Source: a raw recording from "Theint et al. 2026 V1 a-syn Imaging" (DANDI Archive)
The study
Lewy body dementias involve alpha-synuclein aggregates in cortical neurons and impaired visual perception. The authors injected primary visual cortex (V1) of Thy1-jRGECO1a mice with alpha-synuclein pre-formed fibrils, which seed aggregates, or a control solution, and imaged the awake mice through a cranial window over the following months.

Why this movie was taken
It is one of many recordings made to compare spontaneous and visually evoked activity. The mouse is head-fixed before a black screen, 3 months after injection; the file does not say which injection it got. Two-photon imaging, upper layers of V1. jRGECO1a (red calcium indicator, shown in grey) brightens in neurons and their processes when they fire; it does not report aggregates. Left: fluorescence. Right: rise above each pixel's 30th percentile in this clip, black 0% to white +77%, smoothed; faint flickering grain is photon noise. 150 frames, 0.4 s apart (4 raw frames at 10 Hz averaged), 0 to 59.6 s, an excerpt of a longer recording. Pixels 1.1 µm. Frames were rigidly aligned; motion in depth remains and bleaching is uncorrected. Averaging blurs fast events. No stimulus times; the clip may be uneventful.

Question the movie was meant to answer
Which neurons or processes, if any, change in brightness without visual stimulation, when, where, and how much together?

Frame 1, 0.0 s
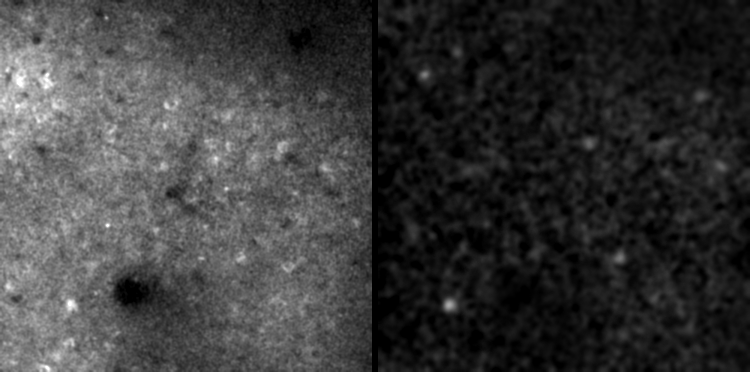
The upper layers of an awake mouse's visual cortex are mostly quiet at this moment, with only a few neurons above their own baseline. Thy1 drives jRGECO1a mainly in excitatory pyramidal cells. Some of their bodies show as small bright patches or partial rings, as expected for an indicator largely kept out of the nucleus, set in a hazy neuropil of dendrites and axons. The round dark gap is probably a blood vessel, which carries no indicator, and the dim corner is probably shadowed by a vessel above.

When a pyramidal cell fires, calcium enters through voltage-gated channels and jRGECO1a brightens, then fades over some hundreds of milliseconds as calcium is cleared. Without a stimulus, such firing reflects recurrent cortical input and the animal's arousal and movement. The recording asks how strong and how shared this activity is, since seeded alpha-synuclein could disturb synapses and excitability; this animal's injection is unknown.

The clearest signal is a soma-sized spot beside the presumed vessel, matching a bright cell in the fluorescence image, so it has probably just fired. About five scattered spots are weakly raised, while the neuropil shows no coherent rise, arguing against a population-wide event. One frame cannot show whether these cells are rising or decaying.

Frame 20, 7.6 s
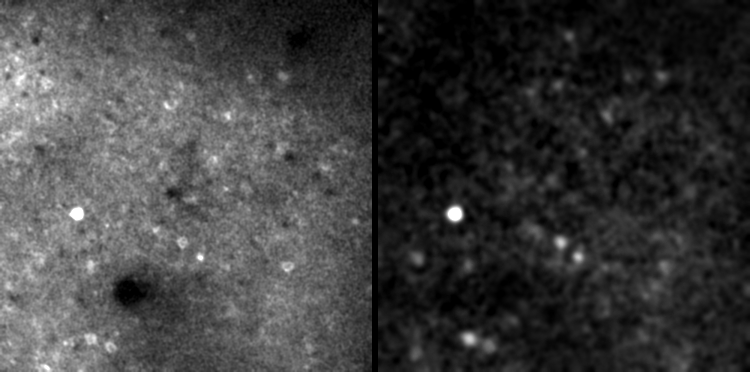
Scattered pyramidal cells fire in brief, sparse bouts that gather into a small cluster of co-active cells by 7.6 s. The cell beside the presumed vessel is back near baseline by 0.4 s, so its signal was a short transient; in Thy1-jRGECO1a mice the signal halves within about 110 to 180 ms once a response ends [PMC6181368]. A neuron above and left of the vessel, a ring at 2.4 s, is quiet at 4.0 s, then returns much brighter at 7.6 s, beyond the display's top. That probably reflects a burst of several spikes, since calcium sums when spikes arrive faster than it is cleared.

At 6.4 s the neuropil rises faintly in the upper-left corner, and at 6.8 s a neuron there reaches the display's top with weaker neighbours around it, then falls within 0.4 s. Local input driving a brief burst is a good guess. A weak field-wide neuropil rise at 5.2 s, by contrast, comes with no strongly active cell body.

A cell near the lower edge is raised with the ring-shaped neuron at 2.4 and 7.6 s, which hints at shared input, though two coincidences could be chance. At 7.6 s its neighbour and two spots right of the vessel join. Most cells stay quiet, so this is partial coordination, not a population-wide event.

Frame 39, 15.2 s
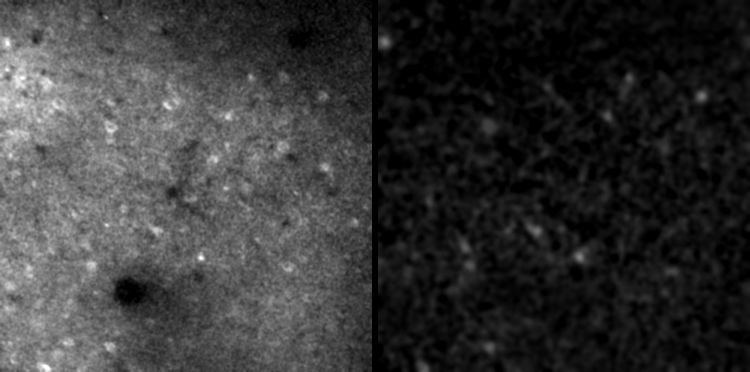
The cortex falls mostly quiet, passes through one weak shared rise, then recruits a second, largely different group of neurons. The strongly active cell above and left of the vessel stays clearly raised through 8.8 s, longer than one transient should last, so it probably keeps spiking before reaching baseline by 10.0 s; its lower-edge partners are down by 8.8 s. At 9.2 to 9.6 s the neuropil rises weakly while a few cells to the right brighten.

From 12.4 s about four neighbouring cells mid-field brighten together, two strongly, with a diffuse neuropil rise around them. One is gone by 13.2 s, but the strong two hold until 13.6 s, when a third peaks beside them. Lasting over a second, this probably reflects repeated spiking rather than a single volley. Shared local input is a good guess, though slight movement in depth could add to the haze. By 14.0 s three are only weakly raised, while a cell left of the vessel is active on its own, and at 14.4 s a far-right cell follows. By 15.2 s activity is sparse and weak.

The earlier strong cell stays quiet at 12.8 s, so these are shifting subsets rather than one fixed ensemble. The compact spot right of the vessel recurs from 7.6 to 9.6 s and from 12.4 to 15.2 s; it is smaller than the ring-shaped cell bodies, so it may be a dendrite in cross-section.

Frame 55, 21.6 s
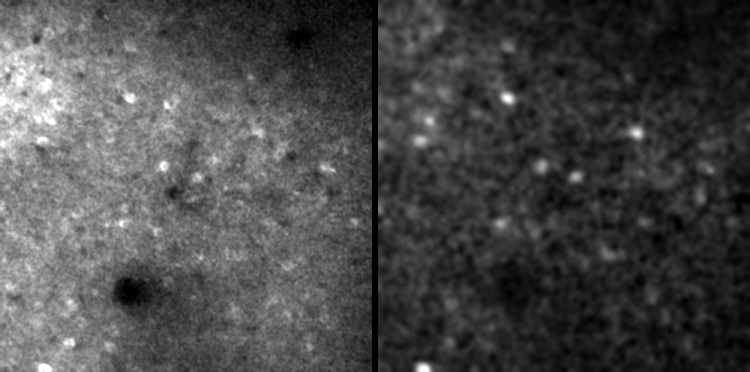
The cortex goes from near silence through several small firing groups to the most widespread activity so far, which begins within a single 0.4 s step. Almost nothing fires at 16.4 s. Two cells, one at the left edge near the vessel's level and one at the lower edge, are raised together at 17.2 s and down by 18.4 s. At 18.8 to 19.2 s an upper-left-edge neuron and then another lower-edge cell and one to the upper right of the vessel brighten. The left-edge cell returns strongly at 20.0 and 20.4 s without its lower-edge partner, which passes the display's top at 21.2 s and stays strong at 21.6 s when the first is quiet, so their pairing is loose.

A mid-field neuron and a cell far to the lower right of the vessel are strong at 20.0 and 20.4 s. By 21.6 s these have faded and about six other cells have brightened above the vessel, as the neuropil jumps from baseline, most toward the upper left. The tissue's dark gaps keep their shape across this step, so sparse spiking plus wider synaptic input, perhaps from a change in arousal or movement, is a better explanation than a shift in depth. Most visible cells still stay near baseline.

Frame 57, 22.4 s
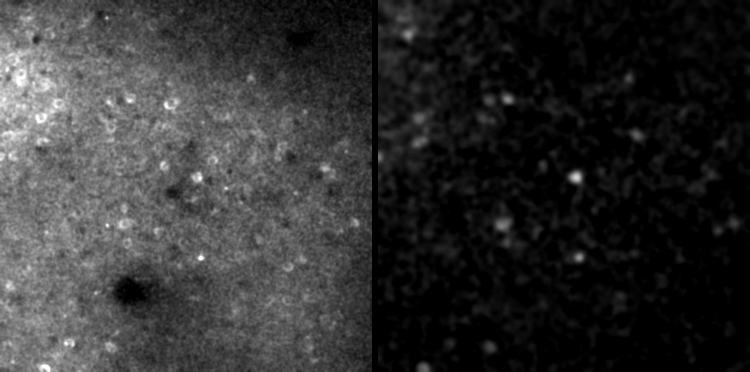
The widespread bout peaks at 22.0 s as a staggered relay through different cells, then subsides within 0.4 s. By 22.0 s the lower-edge cell and one mid-field cell have fallen close to baseline and two other early cells are fading. Meanwhile a neighbouring pair near the left edge brightens, and a neuron just above the vessel jumps from weak to beyond the display's top, probably a burst of spikes. By 22.4 s the pair and this neuron are only modestly raised. One mid-field neuron stays bright throughout, suggesting continued firing. Shared drive could bring these cells near threshold, with each cell's own inputs setting when it spikes.

The neuropil climbs a little further at 22.0 s, then drops across the field by 22.4 s, in the same step in which the bursting cells lose about half their signal. In Thy1-jRGECO1a mice the signal halves within about 110 to 180 ms [PMC6181368], so ending synaptic activity can explain the drop. Cell rings look crisper partly because the haze around them is gone; a small change in depth may add to this, since the compact spot right of the vessel sharpens too. Its earlier recurrences may therefore partly reflect focus rather than dendritic calcium.

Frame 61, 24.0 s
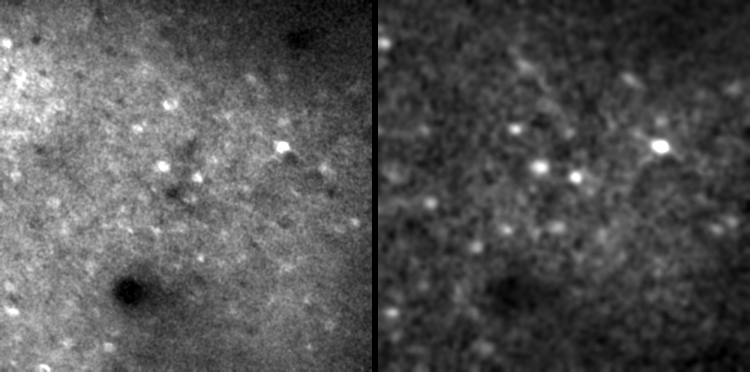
After a lull, the cortex enters a second, broader bout, with a few neurons firing strongly against a field-wide neuropil rise. One mid-field neuron stays bright from 22.4 to 24.0 s, outlasting a single transient, so it probably keeps spiking while most others are quiet. Its left neighbour climbs from weak to strong by 24.0 s, and a cell above that pair appears at 23.6 s. A neuron far to the right jumps beyond the display's top within 0.4 s at 24.0 s, with short processes around it raised too, probably dendrites sharing its burst's calcium.

The neuropil begins rising at 23.6 s and climbs sharply by 24.0 s, while the presumed vessel stays dark, as expected if the signal comes from indicator-bearing tissue. Widespread synaptic drive could explain this, but many upper-left cell rings vanish and the compact spot fades, so the focal plane has probably shifted. Some newly bright cells and streaks may simply have come into focus.

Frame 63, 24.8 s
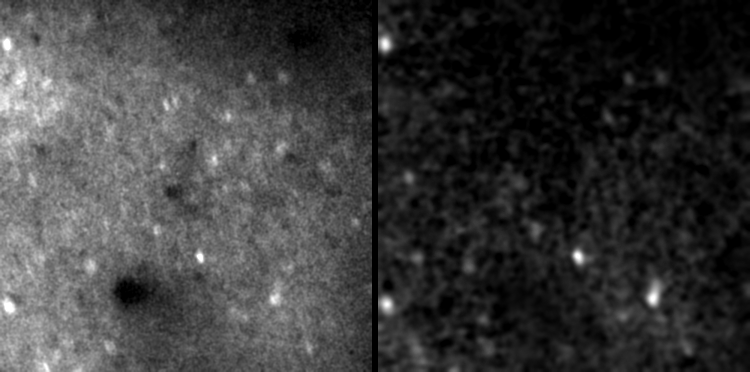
The second bout collapses over 0.8 s, first as several neurons apparently stop firing and then as the tissue moves. The left mid-field neuron, its bright neighbour and the cell above them lose 70 to 90% of their signal by 24.4 s, while the tissue's dark gaps stay sharp. A half-decay of 110 to 180 ms in Thy1-jRGECO1a mice [PMC6181368] allows a drop this steep, so the end of spiking is enough to explain it. The far-right neuron keeps about three quarters of its signal at 24.4 s, still in sharp tissue, and is near baseline by 24.8 s. That supports a real burst with some continued firing.

The neuropil is still raised at 24.4 s. By 24.8 s it is near baseline in the upper part of the field and still somewhat raised lower down, and many spots are stretched or doubled along one direction, as expected if the brain moved during averaging. The compact spot and a cell to the lower right of the vessel brighten progressively, while two left-edge neurons are strong at 24.8 s, the upper one already raised since 24.0 s. These could be firing, perhaps with the animal's movement, but a change in focus could produce the same pattern.

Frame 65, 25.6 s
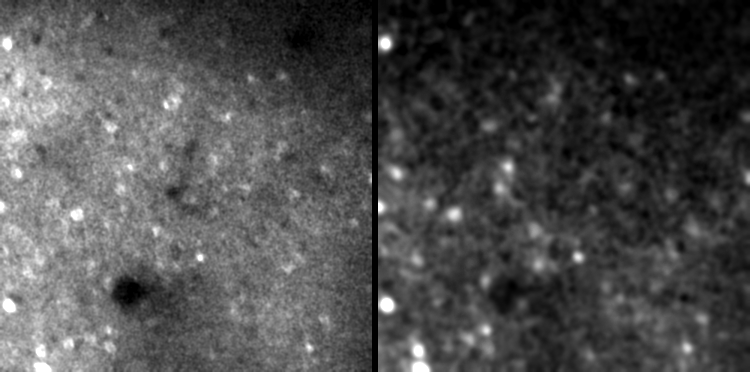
The cortex enters a third bout, this time with more neurons active at once, mainly in the left and lower parts of the field. The two left-edge neurons stay near or beyond the display's top from 24.8 to 25.6 s, far longer than this fast indicator takes to clear one transient, so continued spiking is likely. A pair at the lower edge jumps up by 25.2 s and holds. By 25.6 s about ten more cells above, left of and below the vessel are raised, several from near baseline within 0.4 s.

The neuropil climbs over the same 0.8 s, to nearly 20% above its usual level in the lower part of the field but only about 6% in the upper part, leaving the vessel as a dark gap. That fits growing local synaptic drive, perhaps from arousal after a movement. Focus is still a concern: the tissue's dark gaps remain shallower than usual throughout, so some newcomers may have moved into view. The strong cell to the lower right of the vessel vanishes by 25.2 s; its smeared shape at 24.8 s points to movement, although calcium clearance could be equally fast.

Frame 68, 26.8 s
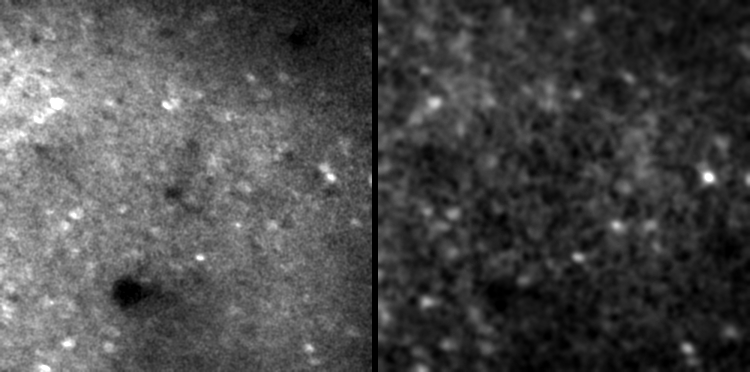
The third bout holds for about 0.8 s, then activity passes to a smaller, different set of cells. The lower left-edge neuron and the upper cell of the lower-edge pair stay near their peak through 26.4 s. Clearance alone would have removed most of that signal within half a second, so they had probably kept spiking. Both drop steeply at 26.8 s, when the tissue's dark gaps blur again, so movement probably adds to the loss. The upper left-edge neuron fades by degrees from 25.6 to 26.8 s, more slowly than the indicator decays, as expected if its spiking tapers off.

A pair of cells in the upper middle strengthens at 26.0 s and fades by 26.8 s. A different neuron close above the vessel and another to its right appear at 26.4 s, and a far-right cell and an upper-left cell at 26.8 s. The neuropil, previously raised most toward the lower left, is now raised mainly in the upper half, perhaps from shifting synaptic input. However, the compact spot vanishes at 26.4 s and returns at 26.8 s, so movement in depth may account for some of these newcomers.

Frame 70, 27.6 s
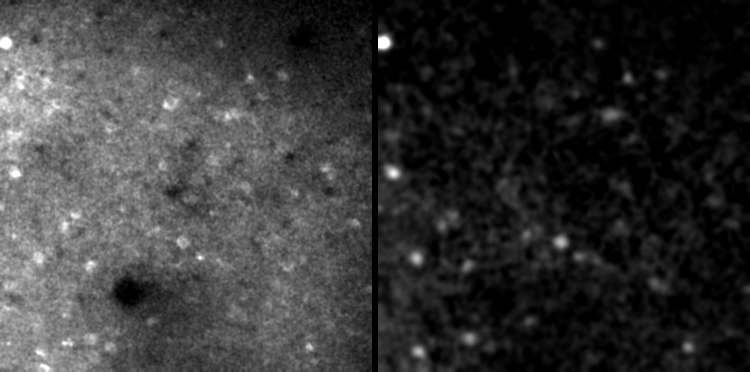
The network-wide drive dies away while a few neurons fire strongly, so spiking here does not need a raised neuropil. The neuropil falls in two steps, slightly by 27.2 s and then to near baseline by 27.6 s. Against this drop, the upper left-edge neuron that had faded by 26.8 s is bright again at 27.2 s and beyond the display's top at 27.6 s, probably a second burst whose calcium adds up. The far-right cell is still strong at 27.2 s and near baseline by 27.6 s, so its firing probably continues briefly before stopping.

By 27.6 s another neuron farther down the left edge is strong, a lower-edge cell from the third bout has returned, and cells left of the vessel and to its upper right are also raised. The tissue's dark gaps sharpen over the same interval, so the brain is probably settling after its movement, which may exaggerate the neuropil fall and help some cells reappear. The upper-left cell fades within 0.4 s, which calcium clearance or focus could explain.

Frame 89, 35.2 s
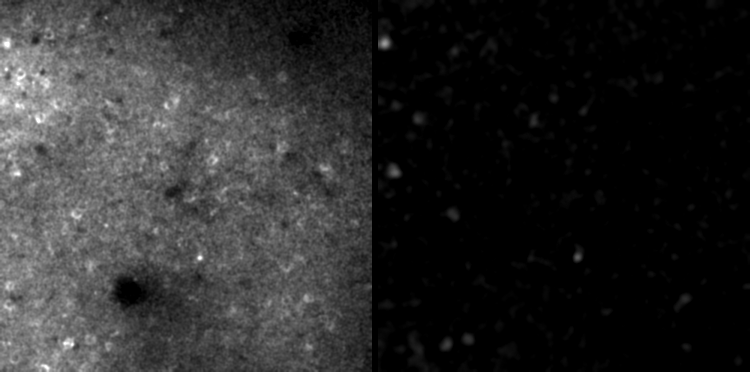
The cortex drops into near silence, fires sparsely for several seconds, then passes through another weak, field-wide rise. By 28.8 s the bursting upper-left-edge neuron and nearly all others are at baseline while cell rings stay crisp, so this lull is probably a real pause in spiking rather than lost focus.

A neuron to the right of the vessel is already strong at 30.8 s and passes the display's top at 31.2 s while its neighbours stay nearly quiet and rings look unchanged, the clearest sign here of an isolated burst. It loses about two thirds of its signal by 31.6 s, consistent with fast calcium clearance, and is gone by 32.8 s. At 32.4 s the neuron above and left of the vessel that burst at 7.6 s fires again on its own.

By 34.0 s the neuropil rises across the field, more in the lower half, and two lower-left neurons brighten strongly amid local haze, suggesting broad synaptic drive with a local focus. At 34.8 s, with the neuropil already low, the two left-edge neurons from 27.6 s fire strongly together and are fading by 35.2 s. Shared input is likely for a pair that recurs, though the compact spot brightens too, so a small focus shift may contribute.

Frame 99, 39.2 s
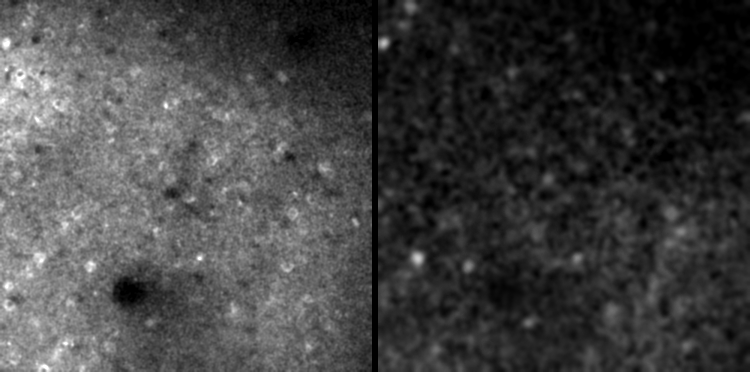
The cortex alternates between near silence and brief field-wide rises, while single neurons fire largely on their own. Almost everything is at baseline at 36.0 s. The neuron to the right of the vessel that burst at 31.2 s is then strongly raised at 36.4 s, again nearly alone, and gone by 37.2 s, so it probably fired a second short isolated burst.

At 38.0 s another neuron farther right is brightest against a weak, diffuse neuropil rise. By 38.4 s the haze has vanished but that cell keeps a faint signal, as expected for decaying calcium. The haze's loss within 0.4 s is compatible with synaptic activity ending, since the signal halves within about 110 to 180 ms in Thy1-jRGECO1a mice [PMC6181368], and the tissue's dark gaps do not change.

By 39.2 s the neuropil is raised again, most toward the lower right, and two neurons left of the vessel brighten. The upper-left-edge neuron and compact spot return together, as at 35.2 s. A small focus shift could contribute to that pairing, but the surrounding tissue stays sharp, so shared synaptic drive is the more likely cause of the wider rise.

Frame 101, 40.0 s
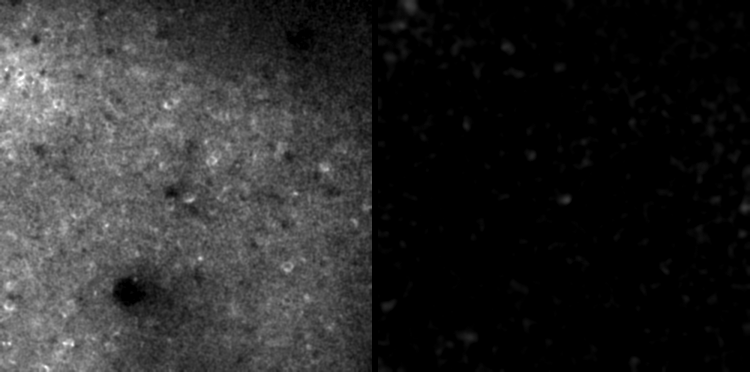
The field-wide activity ends within 0.8 s and the cortex returns to near silence. The neuropil falls in two steps, partly by 39.6 s and then across almost the whole field by 40.0 s, so low that even the grain drops out of the change map. Waning synaptic drive is the likely cause: two steps of 0.4 s leave ample time for this fast indicator to decay, and the tissue's dark gaps stay equally sharp throughout. The compact spot dims in step, so a slight change in depth is not excluded.

The brighter of the two neurons left of the vessel is weak at 39.6 s and gone by 40.0 s, which fits calcium clearance after brief firing; its neighbour and the upper-left-edge neuron have largely faded by 39.6 s. A cell in the upper-left corner and another at the right edge peak at 39.6 s as the neuropil falls, then fade. At 40.0 s only a mid-field cell is weakly raised, so little spiking outlasts the bout.

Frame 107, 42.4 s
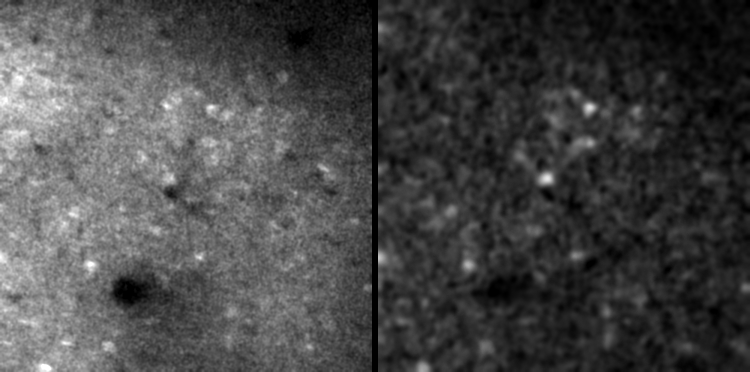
The cortex climbs out of near silence in two stages: a few cells fire from 41.2 s, then a field-wide rise at 42.4 s coincides with tissue movement. Almost nothing is raised at 40.4 s. At 41.2 s a neuron at the upper left edge and one at the lower edge brighten strongly together. The lower-edge cell is still strong at 41.6 s and weak by 42.0 s, so it probably fires a little longer; the upper one has mostly faded by 41.6 s, which calcium clearance after a short burst would explain. A far-right cell peaks at 41.6 s and fades, while a cell just above and left of the vessel keeps a modest signal throughout, probably from continued low-rate firing.

At 42.4 s the neuropil jumps within 0.4 s and a cluster brightens in the upper middle, led by a mid-field cell. Synaptic drive could recruit them, but upper-left rings and dark gaps blur and several spots stretch sideways, so many newcomers may reflect movement.

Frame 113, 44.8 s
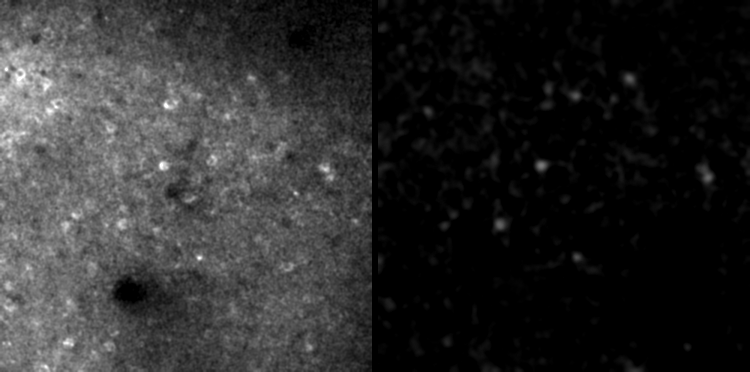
The cortex sustains a staggered bout through changing cells, then drops abruptly into near silence. The mid-field leader stays bright at 42.8 s and is nearly gone by 43.2 s, as the neuropil ebbs and upper-left rings sharpen. That supports movement as part of the 42.4 s haze. The neuropil rises again at 43.6 s with rings still crisp, making synaptic drive more credible, and several cells above and right of the vessel brighten in a short row. Most fade by 44.0 s, so they fired briefly or passed through focus.

A far-right pair of spots stays strong from 43.2 to 44.4 s, probably reflecting sustained spiking. At 44.4 s a neuron just above the vessel jumps beyond the display's top, probably a burst. By 44.8 s it is weak, although its ring remains visible, while the neuropil collapses everywhere. The compact spot, raised since 42.8 s, dims too, so a depth shift probably exaggerates this fast ending.

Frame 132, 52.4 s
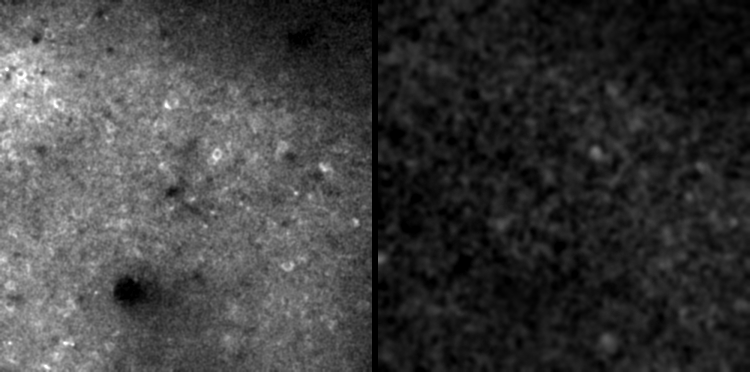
The cortex's background drive stays low after the bout, but a small mid-field group fires repeatedly, led by the neuron just above the vessel. That neuron, which burst at 22.0 and 44.4 s, does so again at 45.2, 46.4, 47.6 to 48.0 and 49.6 to 50.0 s, with weaker or no signal between. One neighbour toward mid-field joins at 46.4 and 47.6 s. Another is still raised alone at 46.0 s, peaks at 46.4 s and is gone by 47.2 s; a third joins at 47.6 s. These neurons lie close together, so shared local input is a good guess. The neuropil is only moderately raised at these moments.

At 48.8 s the neuropil rises weakly as a cell to the upper left of the vessel and one at the lower right brighten; both are fading by 50.0 s. The leading neuron's burst at 49.6 to 50.0 s is largely private, since its former partners are quiet or weak, and it has cleared by 51.2 s.

The neuropil is weakly raised on the right at 51.2 s, falls to its lowest at 52.0 s, then jumps across the whole field by 52.4 s, with one mid-field ring modestly raised. The tissue's dark gaps do not change at that jump, so brief synaptic drive is more likely than a depth shift.

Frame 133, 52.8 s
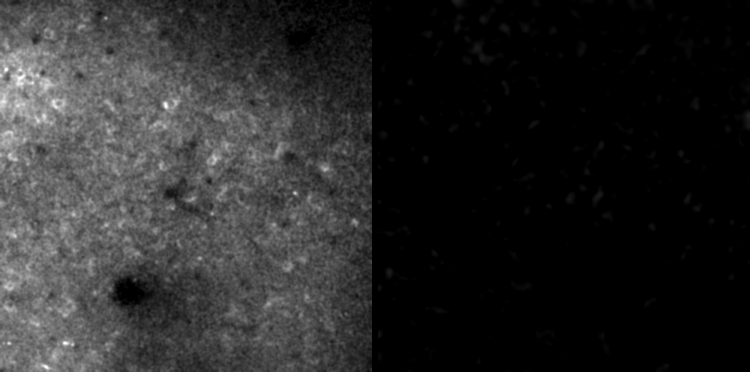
The weak field-wide rise ends within a single 0.4 s step, and waning synaptic activity is enough to explain it. The neuropil falls by about 13% almost evenly across the field, below the map's baseline but not to the low of 52.0 s, so it loses about two thirds of the preceding rise. In Thy1-jRGECO1a mice the signal halves within about 110 to 180 ms [PMC6181368], so axons and dendrites could clear that much calcium in the time available. So even a drop could also include an instrument-wide dimming, which one channel cannot exclude.

The anatomy gives no sign of movement: the dark branching gap in mid-field, perhaps a small vessel, keeps its place and contrast, and cell rings remain visible around it. The modestly raised mid-field neuron disappears from the change map in the same step, which fits weak firing that stops with the shared drive.

No neuron brightens strongly; only a weak signal appears at the right edge. This quiet moment is therefore more likely a brief pause in activity than lost focus.

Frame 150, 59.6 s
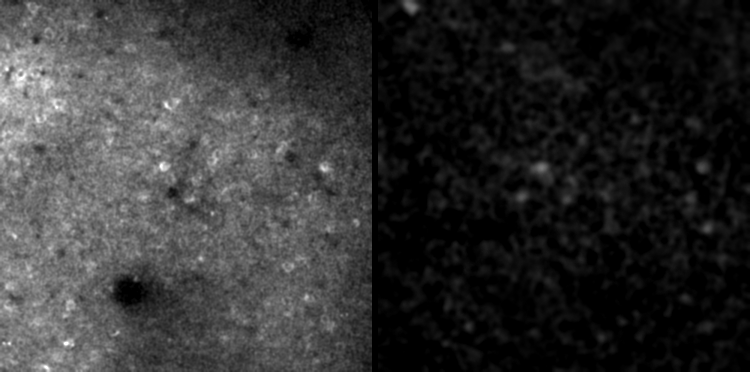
The cortex ends the clip with weak, repeated field-wide rises and only sparse firing. The neuropil is near its floor at 53.2 s. Several left-side spots at 54.0 s coincide with blurred rings and dark gaps, so they may reflect movement, but at 54.4 s the tissue is sharp again and about five cells around and above the vessel are modestly raised, including the one just above it, so a small shared bout is likely. Near silence returns at 55.2 s with crisp rings, making it a credible pause.

The neuropil rises at 55.6 s, mainly on the right by 56.0 s, without a strongly active cell body. An upper-middle neuron then fires alone at 56.8 s. After a dip at 57.2 s the neuropil holds a steady, weakly raised level from 57.6 to 59.6 s.

A far-right cell and a mid-field cell brighten modestly at 58.8 s, and by 59.2 to 59.6 s another mid-field neuron and one at the top-left edge join. None approaches the earlier burst-like signals. Over this minute, spontaneous firing involved shifting small groups and isolated cells, with some shared rises hard to separate from motion.

